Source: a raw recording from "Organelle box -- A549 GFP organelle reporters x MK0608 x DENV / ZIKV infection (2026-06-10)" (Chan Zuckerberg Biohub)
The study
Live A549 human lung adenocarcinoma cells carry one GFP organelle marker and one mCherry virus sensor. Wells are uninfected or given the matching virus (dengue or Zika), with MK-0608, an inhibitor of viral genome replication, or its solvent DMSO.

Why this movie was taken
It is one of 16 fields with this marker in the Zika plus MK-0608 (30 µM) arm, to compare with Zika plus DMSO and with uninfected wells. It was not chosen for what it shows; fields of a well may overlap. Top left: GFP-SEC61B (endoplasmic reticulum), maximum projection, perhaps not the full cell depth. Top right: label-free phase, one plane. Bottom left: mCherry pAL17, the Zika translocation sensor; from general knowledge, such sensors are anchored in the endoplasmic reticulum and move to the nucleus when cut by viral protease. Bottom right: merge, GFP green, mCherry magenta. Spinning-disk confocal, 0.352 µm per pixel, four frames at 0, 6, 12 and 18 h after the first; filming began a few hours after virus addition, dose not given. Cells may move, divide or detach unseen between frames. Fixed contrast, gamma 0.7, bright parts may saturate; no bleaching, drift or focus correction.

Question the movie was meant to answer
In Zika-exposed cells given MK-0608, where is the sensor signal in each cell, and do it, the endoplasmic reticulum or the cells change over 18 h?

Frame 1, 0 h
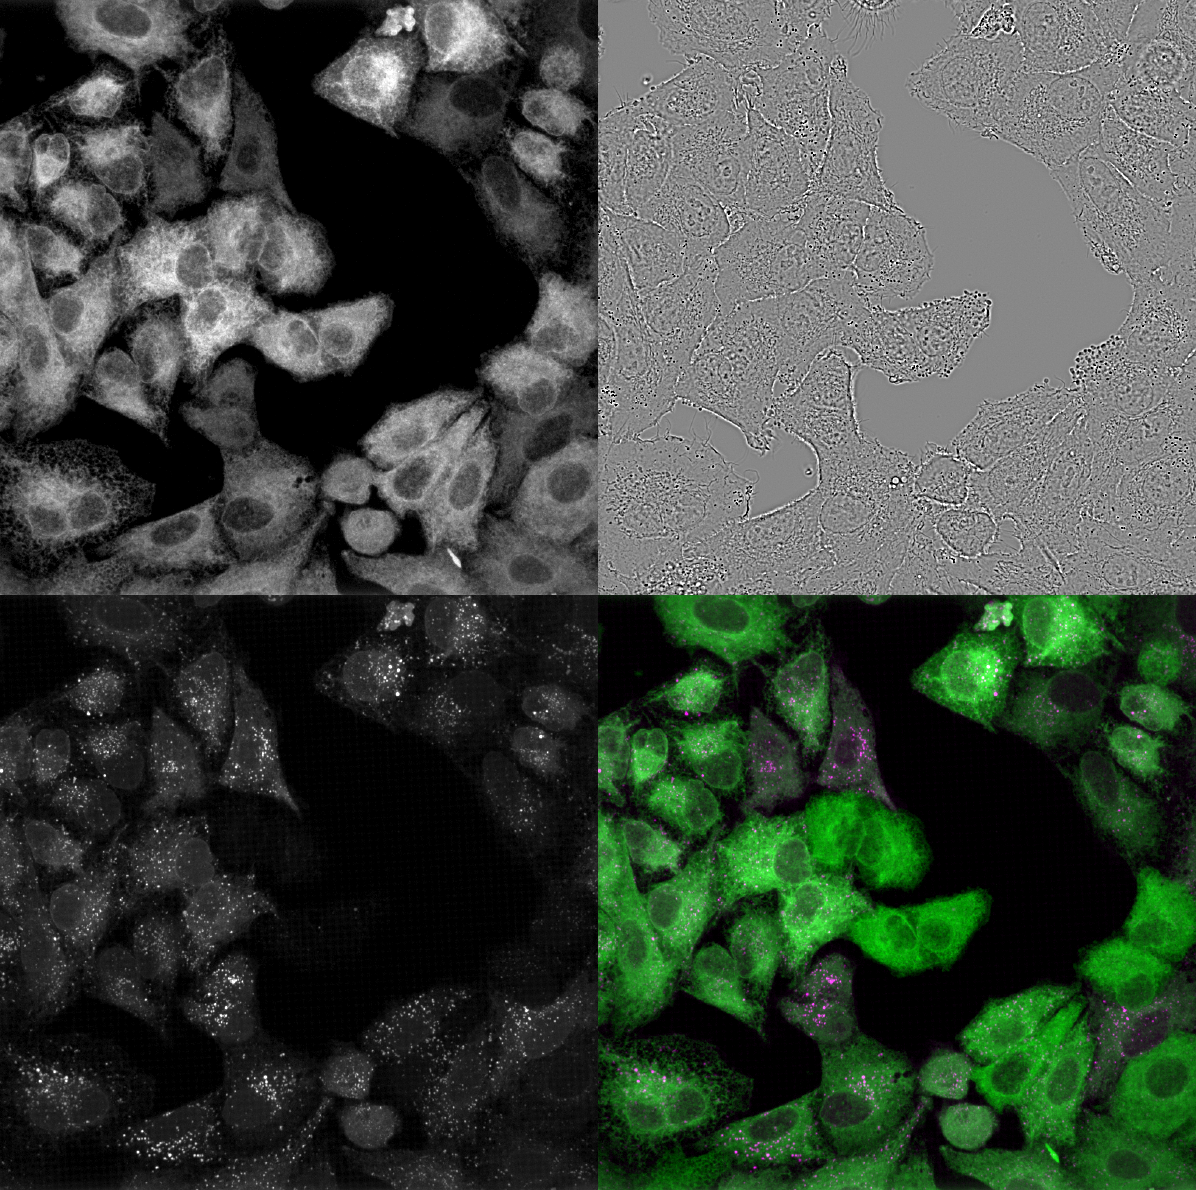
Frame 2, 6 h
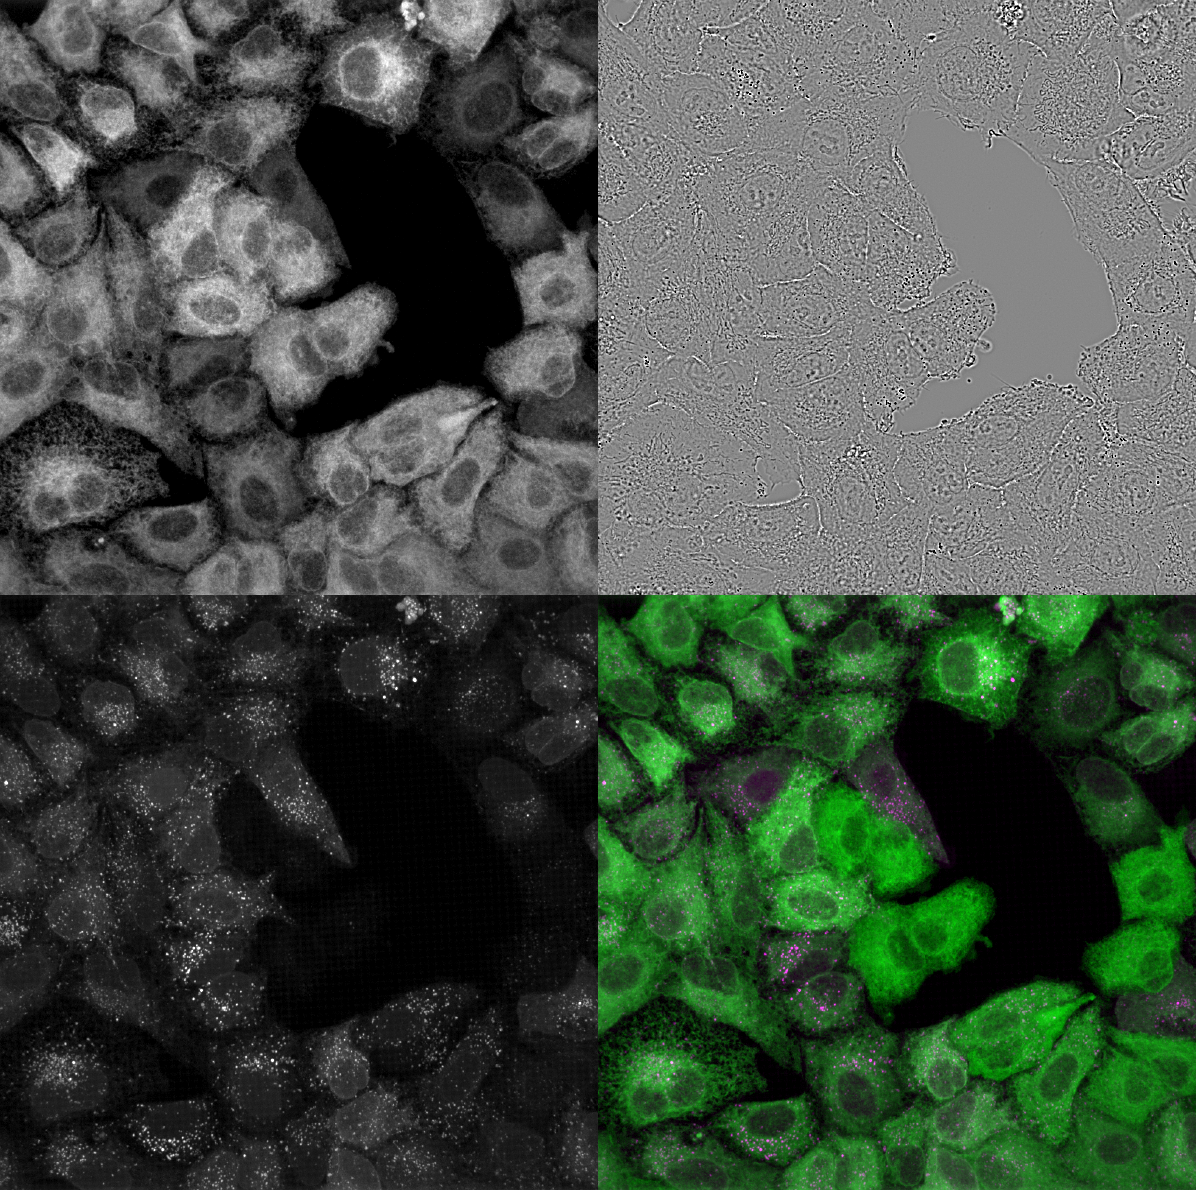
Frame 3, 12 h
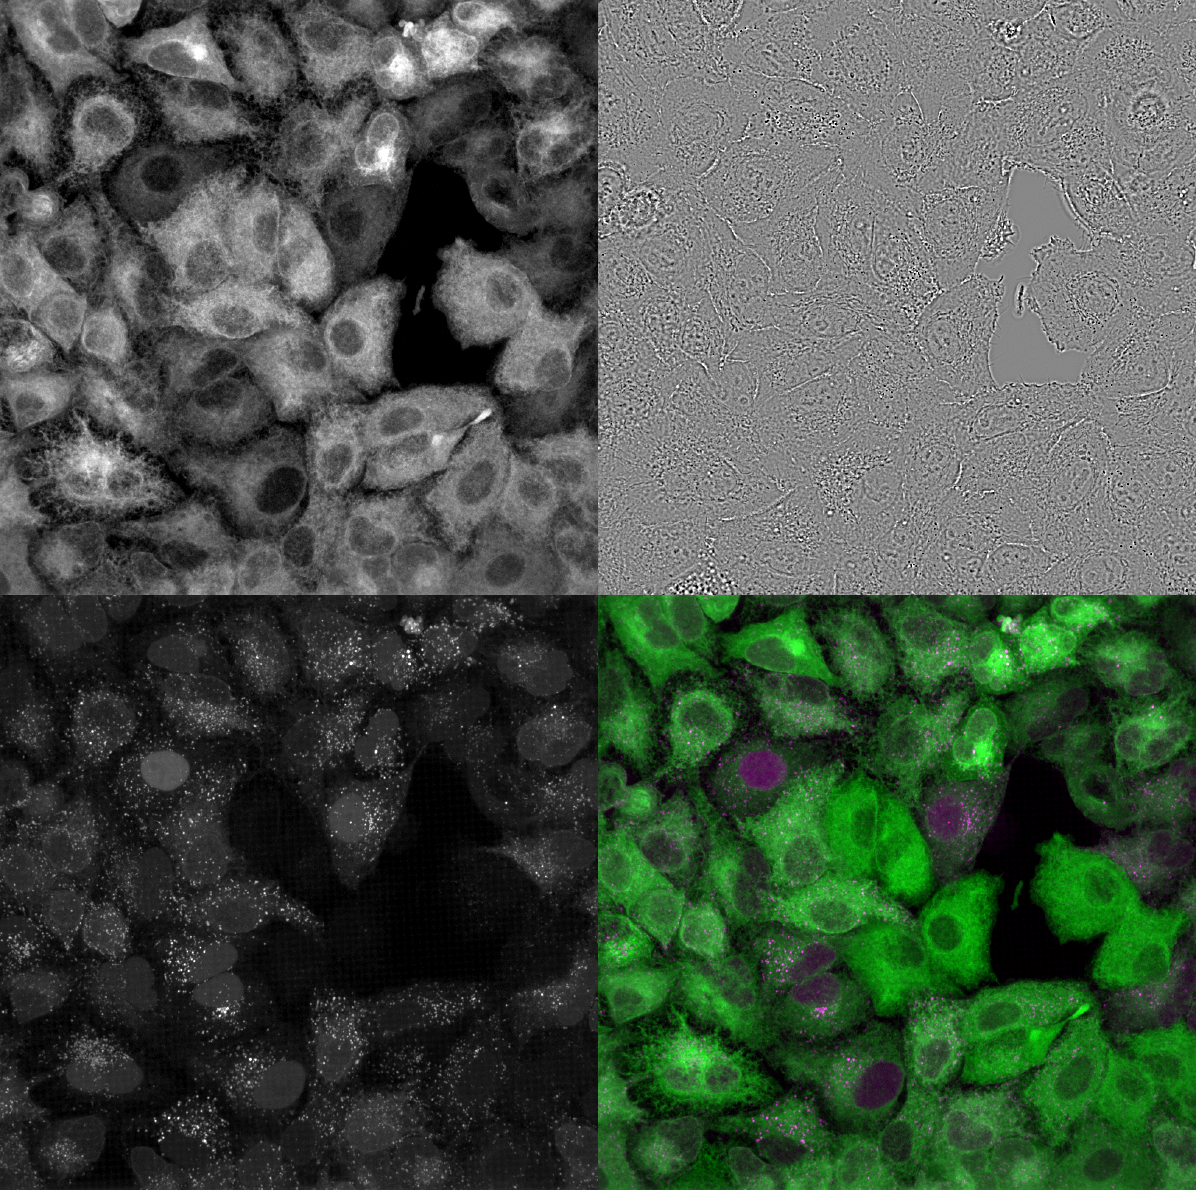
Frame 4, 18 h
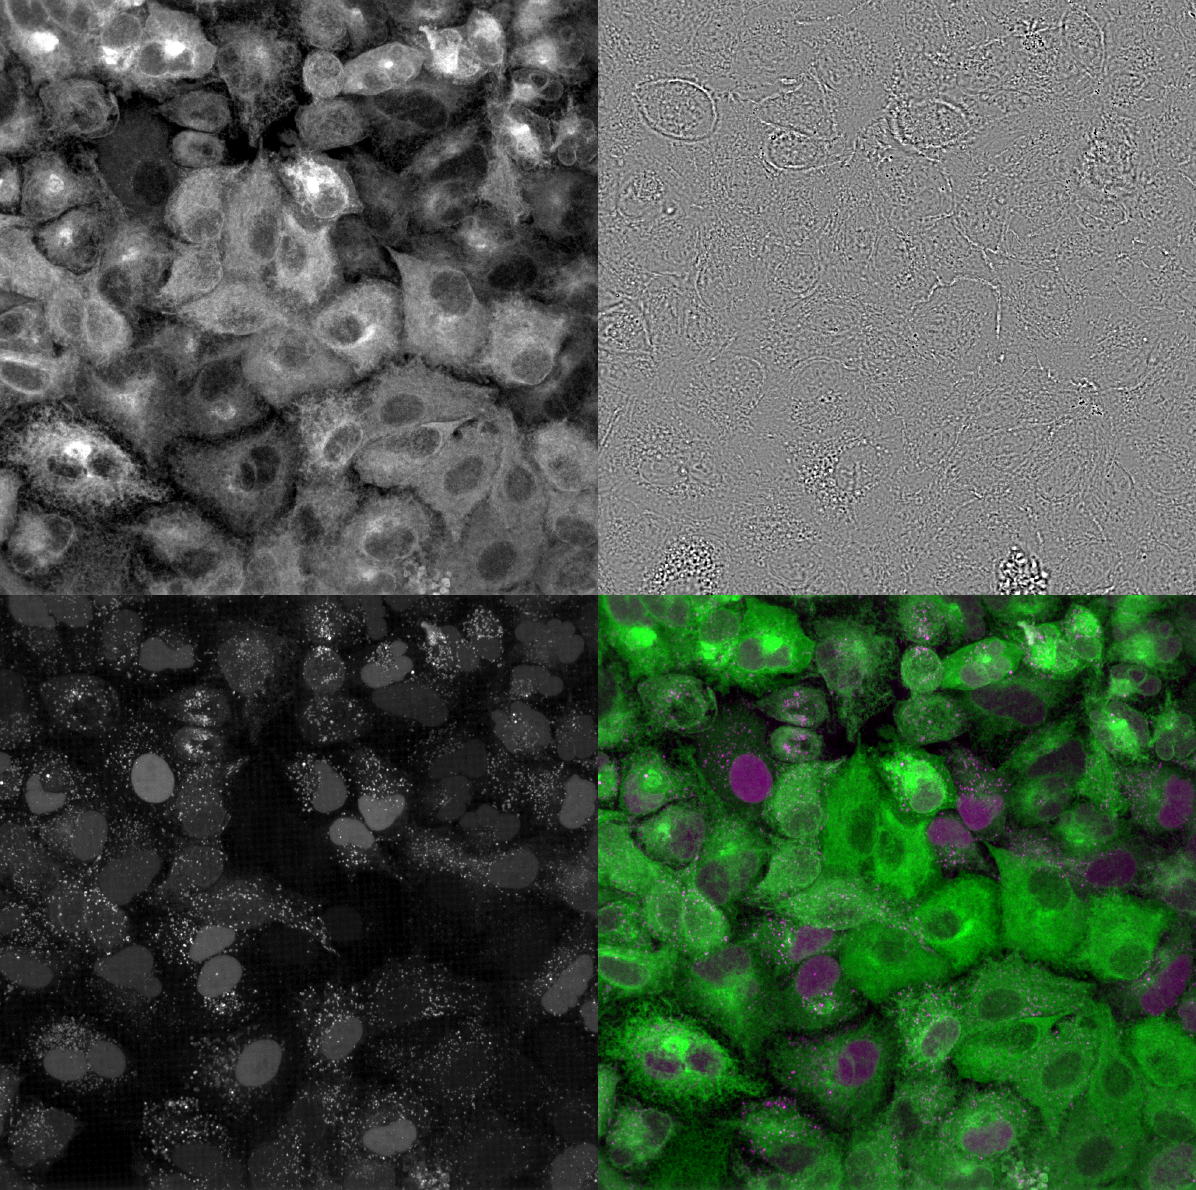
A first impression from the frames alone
Sensor mCherry fills nuclei late despite MK-0608, as if infection is delayed and not blocked. Frames: no nucleus is clearly filled at 0 h. A few are filled at 12 h and many at 18 h, at graded levels. Earlier notes counted about 2 then 16 strongly filled nuclei here, with a similar rise in a second field, more and earlier filling with DMSO, and little in uninfected wells. Known: MK-0608 targets RNA synthesis, so incoming genomes can still be translated. Inference: the abrupt recruitment between 12 and 18 h fits slowed replication or drug escape better than steady protease production from incoming genomes alone. Slow accumulation of cut mCherry past a visibility threshold could give a similar curve.

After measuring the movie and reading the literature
Zika sensor switches on late despite antiviral drug
In three fields of one Zika-exposed well given the replication inhibitor MK-0608, a viral-protease sensor filled 61 nuclei at 18 h but only 3 at 12 h, later than in the untreated infected well and unlike uninfected cells, most simply because the drug slowed the infection without fully blocking it.

What cannot be tested comes first: no viral RNA, NS3, dsRNA, drug dose or replicate well is available, so cause is inferred from one well per infected arm.

The late filling is real. In three Zika plus MK-0608 fields, strictly scored filled nuclei numbered 0, 0, 3 and 61 at 0, 6, 12 and 18 h; the main field had 2 then 21, or 1 then 15 at a higher threshold. In two Zika plus DMSO fields the counts were 0, 9, 59 and 74. Three uninfected fields, two with the drug, had none in 12 frames. A second score that finds nuclei from SEC61B alone agrees on direction: 5/123 then 12/104 in drug wells, 13/48 at 12 h in DMSO, 0/485 uninfected. Filling therefore needs virus exposure and is not drug toxicity or projection haze. The drug well at 18 h lies between the DMSO well at 6 and 12 h, so the shift is 6 to 12 h (interpolated 8 to 9.5).

The reader's argument from abruptness does not hold. DMSO rises as steeply. Six hand-picked nuclei grew only 1.2 to 2.1-fold from 12 to 18 h. By the second score the main field went only from 4/37 to 6/25 and the third drug field reached only 1/32; the population median did not move. Part of the step is a visibility threshold.

The ER panel gives indirect support. At 18 h SEC61B foci touch 9 of 12 filled but 21 of 92 unfilled nuclei in drug fields, and 30/104 nuclei against 12/100 in uninfected drug fields. But foci are fewer than in DMSO at 12 h (34/48), the detector also fires on normal ER (28/77 uninfected at 0 h), there is no excess at 12 h, and NS proteins alone can cluster ER. My earlier nuclear-indentation argument failed its uninfected control (58/100 nuclei) and is withdrawn.

The simplest reading is incomplete inhibition that delays infection (about 68%). Translation of incoming genomes (18%) and a well or dose difference (10%) remain open. Delay and a lower final fraction cannot be separated by 18 h, and resistance is untested.

No paper accompanies the archive. The nearest opened paper, PMC4862633, reports micromolar, relatively weak Zika inhibition by the same compound, though with antigen nearly blocked at 11 µM in Vero cells. Nuclear protease reporters are published. Only the live single-cell time course under this drug is left as new, and my searches were limited.

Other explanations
1. Incoming genomes are translated with RNA synthesis blocked, and cut mCherry slowly passes threshold (about 0.18). For: polymerase target; graded filling; modest growth in tracked nuclei; foci fewer than DMSO; NS proteins alone cluster ER. Against: foci at filled nuclei (9/12 against 21/92) suggest much viral protein, indirectly. Not excluded.
2. Lower effective dose or other difference between wells C4 and D4 (about 0.1). For: one well each, dose not stated, cell layout differs. No internal evidence against; not testable here.
3. MK-0608 lowers sensor expression (about 0.02). For: median cell mCherry at 18 h is 4.6 to 5.0 in uninfected MK against 5.5 in uninfected DMSO, 9 to 16% lower. Against: even with MK scored at >5 and DMSO at >8, 12 h means are 1.0 and 24 per field.
4. Toxicity, mitosis, display, focus or projection artefact (about 0.02). Against: 0 filled in 8 uninfected+MK and 4 uninfected+DMSO frames.

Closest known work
Nearest: PMC4862633 (passages opened). 7DMA, the compound called MK-0608, inhibits Zika in Vero cells: EC50 9.6 µM (yield), 5.7 µM (antigen), 1.3 µM (plaque), 20 µM (cytopathic effect); about 1.7 log RNA reduction at 22 µM and 3.9 log at ≥45 µM; delays disease in mice; called relatively weak. Same: partial inhibition near 30 µM is plausible. Differs: Vero, fixed endpoints; it reports antigen almost completely blocked at 11 µM, which goes against so much activity here.
PMC9640912 (passages opened): ER-anchored, protease-released nuclear reporter in DENV infection, signal from about 8 h, correlated with ER signal. Differs: DENV; no replication inhibitor in the passages read.
PMC10754076 (passages opened): Zika concentrates ER in perinuclear compartments; NS proteins alone suffice. HeLa.
PMC12928577 (passages opened): MK-0608 active against DENV2 in A549 at a fixed endpoint.
PMC13517270 (passages opened): Zika NS3 alone builds a compartment-like structure.
Left as new: only the live single-cell sensor time course under MK-0608 in A549, in one well.

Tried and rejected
Loose detector: scored 10 to 28 objects per uninfected frame; replaced. Top-15 contrast: too few objects before filling to test kinetics. SEC61B focal-bright area: fell in the main field from 9.2% at 0 h to 4.3% at 18 h, against the focus reading, confounded by rounding and density. Nuclear indentation: dropped after a check. Shuffled-position focus test: 30/43 in MK, but near chance in DMSO and shuffles can land on empty areas; replaced by filled against unfilled nuclei. Field-overlap correlation: not conclusive, so overlap of MK fields is not excluded. SEC61B hole counts are incomplete and biased to flat bright-ER cells, so no fraction of cells is claimed.

